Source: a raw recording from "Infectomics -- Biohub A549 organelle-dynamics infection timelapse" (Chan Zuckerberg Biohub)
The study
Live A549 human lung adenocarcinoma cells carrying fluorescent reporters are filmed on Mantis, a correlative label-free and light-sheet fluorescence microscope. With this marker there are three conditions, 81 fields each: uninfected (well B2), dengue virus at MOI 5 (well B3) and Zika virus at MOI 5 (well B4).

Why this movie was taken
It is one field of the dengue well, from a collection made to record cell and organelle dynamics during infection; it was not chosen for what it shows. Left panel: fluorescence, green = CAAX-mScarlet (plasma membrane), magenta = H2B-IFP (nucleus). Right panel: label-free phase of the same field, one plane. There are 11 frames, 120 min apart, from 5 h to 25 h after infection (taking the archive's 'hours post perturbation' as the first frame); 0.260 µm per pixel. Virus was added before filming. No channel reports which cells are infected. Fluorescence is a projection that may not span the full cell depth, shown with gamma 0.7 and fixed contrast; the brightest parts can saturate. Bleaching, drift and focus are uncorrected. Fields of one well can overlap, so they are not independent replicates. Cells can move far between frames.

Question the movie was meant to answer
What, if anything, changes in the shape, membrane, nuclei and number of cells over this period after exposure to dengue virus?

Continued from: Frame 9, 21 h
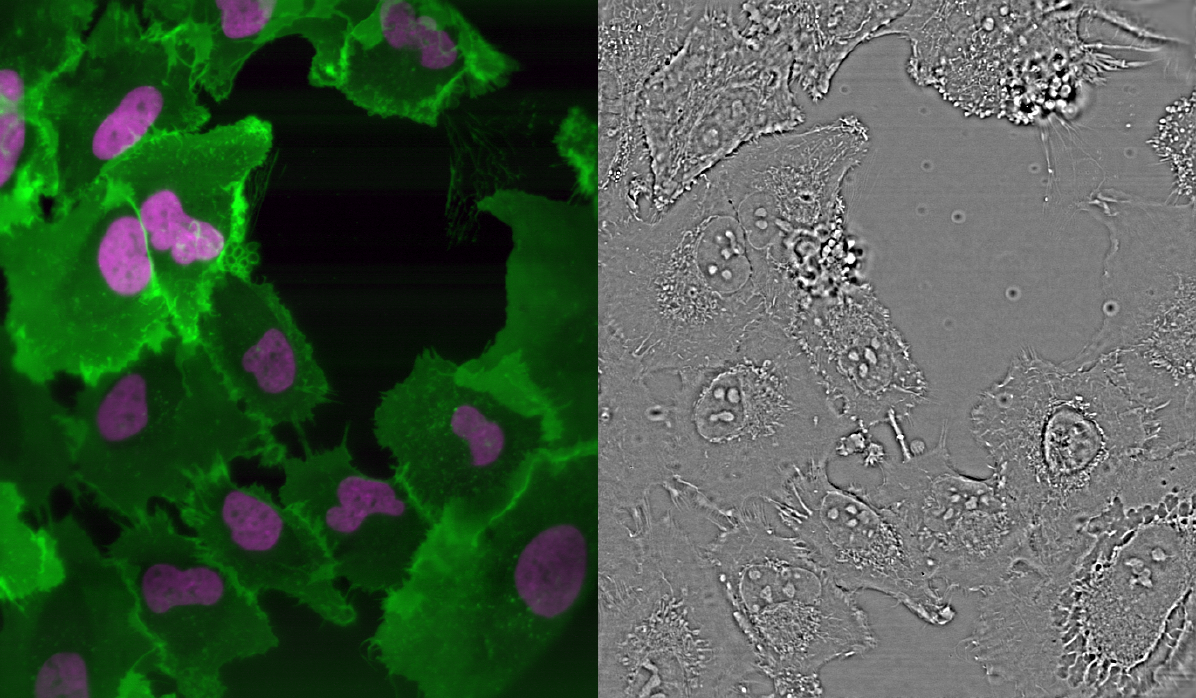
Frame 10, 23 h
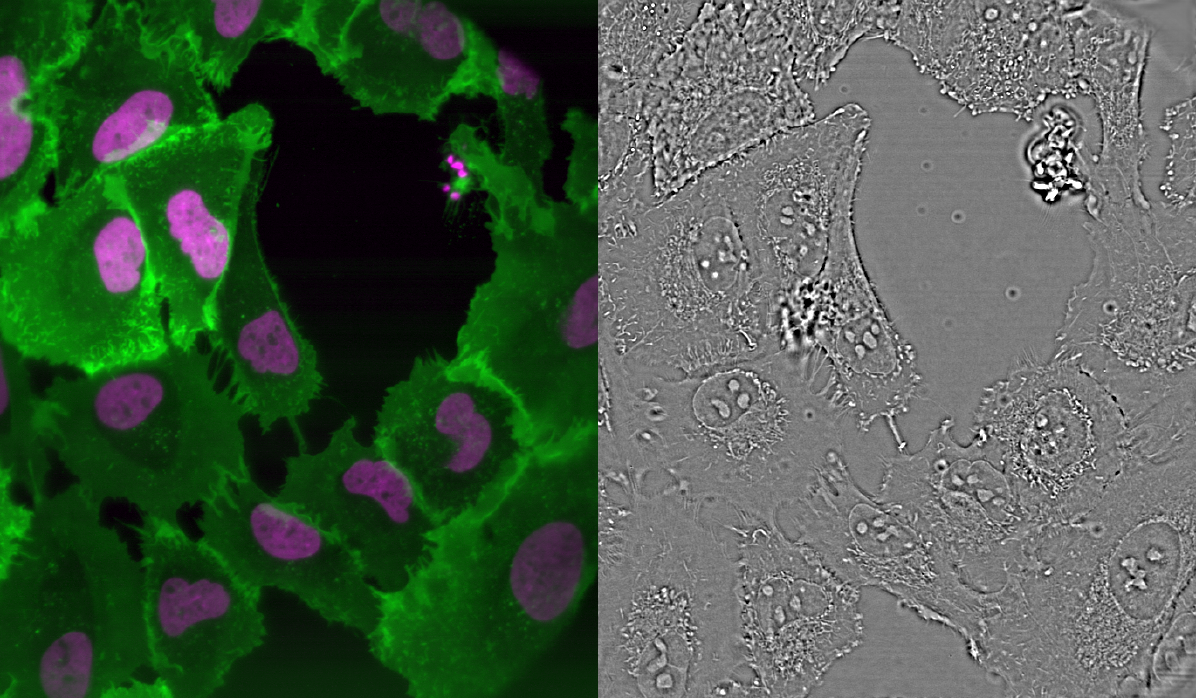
One cell has now died, and the fragmentation of its nucleus makes apoptosis the best reading. At the upper right, H2B has broken into several small, very bright beads within a shrunken membrane remnant, and phase shows a refractile cluster there. This body lies on the old fibre-marked footprint, and the cell above keeps its own lobed nucleus, so it is probably the cell I saw blebbing at 21 h, with its chromatin back within the imaged depth.

The narrow cell has probably gone too. Its bubbles have become a compact granular clump in phase, now clear of the middle daughter's intact nucleus. No H2B beads mark the clump, so its chromatin may still be out of the imaged depth.

Living neighbours are taking the space: the cell below sends a long arm up the vacated edge, and at the upper right an elongated cell has come in beside the corpse. A lamella now reaches the corpse, but overlap leaves unclear whether it belongs to this newcomer or to the large right-hand cell. Dengue could have triggered these deaths, but one unlabelled field cannot show it.

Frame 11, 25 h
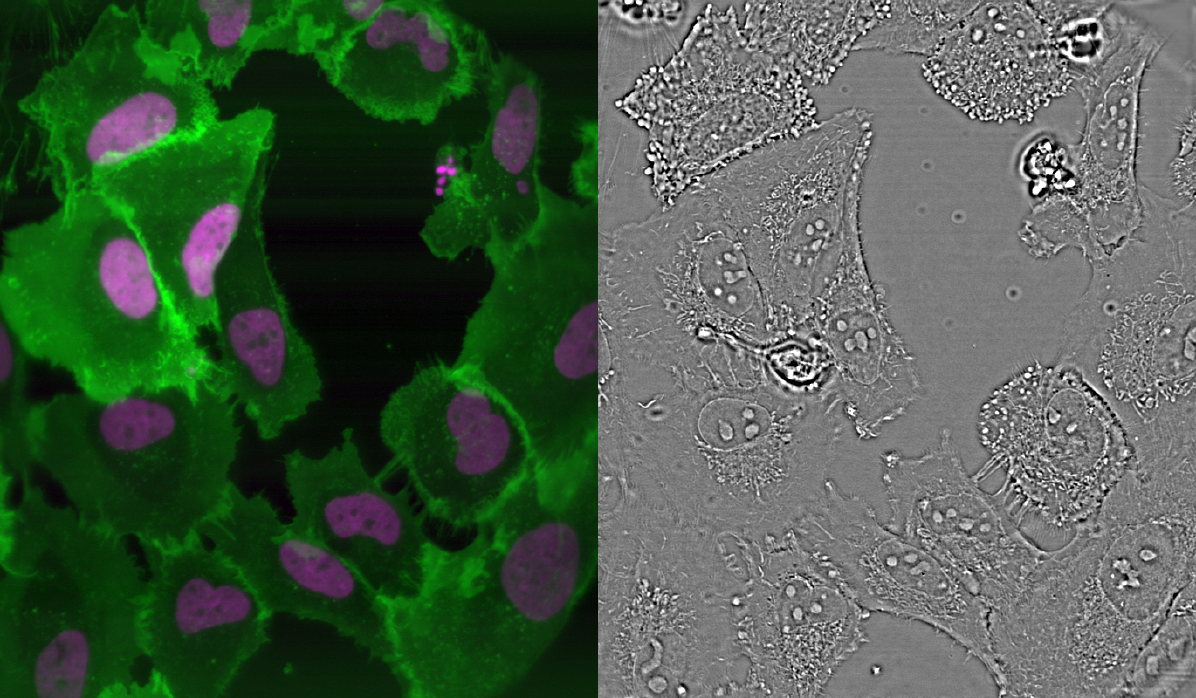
A third cell has now pulled off the substrate. The large cell at the left edge has left its place since 23 h, leaving branched membrane fibres over its footprint and a refractile mass at their upper end, cut off by the frame. Its nucleus is no longer in view. Mitotic rounding and early death can both leave such fibres, and nothing here separates them. Another refractile body, without clear H2B, has appeared beside the top right cell; it could be a detached cell or debris.

No further nucleus has visibly fragmented. The apoptotic cell's H2B beads persist, but most of the membrane signal around them has gone. The living cell beside it has lengthened, the lamella near the corpse now looks like part of it, and it carries a separate dot of chromatin, either a micronucleus or perhaps a fragment of the corpse.

The narrow cell's probable remains have rounded into a refractile body among membrane folds, with only a faint H2B speck; uptake by a neighbour is possible, not shown. The middle daughter's lobed nucleus has become a smooth curve. Two cells along the top and the right-central cell have pulled in and look more granular, but their nuclei are not fragmenting.

Over 20 h, two clear divisions and three probable ones outweigh one clear and one probable death, but edge traffic obscures net growth. No effect can be assigned to dengue without infection status.

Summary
A549 cells crawl by extending actin-driven membrane and retracting their rear, and they round up to divide. From 5 to 9 h they moved actively: one ruffle reversed ends twice, a long process broke, and a folded front opened into a lamella. One cell at the upper right probably divided between 7 and 9 h. By 11 h another was in late mitosis, with paired compact chromatin and retraction fibres. Its probable daughters had respread by 13 h, when a cell at the lower left had probably divided too, and formed a smooth contact by 15 h. A metaphase-like plate at 17 h had given two flat cells by 19 h; the central cell probably divided by 21 h. Meanwhile, incoming and spreading cells narrowed many gaps. At 21 h two cells were blebbing, their own nuclei no longer recognisable in the projection. By 23 h one corpse held beaded H2B, best explained by apoptosis, and the narrow cell had probably died too. By 25 h a third cell had withdrawn from the left edge, fate unknown, while several survivors had pulled in and looked granular, with unfragmented nuclei.

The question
The movie answers partly. It describes the changes but cannot assign them to dengue. Shape and membrane changed throughout, mostly through migration, contact and division; late blebbing (21 h) and withdrawal (25 h) could be injury. Clear nuclear fragmentation appeared in one body (23–25 h). Nuclei in view rose from roughly ten (5 h) to 15 (13–17 h) and about 16 (19 h), partly by edge entry, so net growth is unknown. Divisions show best at 11 and 17–19 h. In three uninfected fields nuclei in view also increased, cells divided, and ruffles and lobed nuclei were common; one held a granular, contracted cell at 25 h. None showed an H2B-bead corpse, whereas one of two other dengue fields held blebbing remains from 21 h. That direction fits late virus-linked death, but a few possibly overlapping fields from one well per condition cannot establish it. Counting deaths across all fields, with viral staining, is needed.

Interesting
1. Retraction fibres may guide daughters back over the mother's footprint. At 11 and 17 h fibres surrounded mitotic cells, and later cells respread there. In other cultured cells daughters respread along such fibres, and oncogenic Ras can sever them (PMC7614879). I am fairly confident of the pattern here, not of guidance. Faster imaging with adhesion markers and local laser cutting of fibres could test it.

2. Nuclear notches, creases and lobes often smoothed within hours, which suggests mechanical deformation by crowding or cytoskeletal tension. Some were not real outlines: the pinched nucleus at 11 h and the C-shaped right-central one at 17–23 h looked whole in phase, so part of the chromatin probably lay outside the imaged depth. Full-depth actin and lamin imaging, with myosin inhibition, could separate these.

3. The narrow cell had a dim, irregular, membrane-crossed nucleus at 15 h, before blebbing at 21 h. This may be early decline or only compression. Confidence is low, with one cell and uncertain identity. Tracking many such cells with a caspase reporter, then staining for dengue, in infected and uninfected wells would show whether it predicts death and whether infection matters.

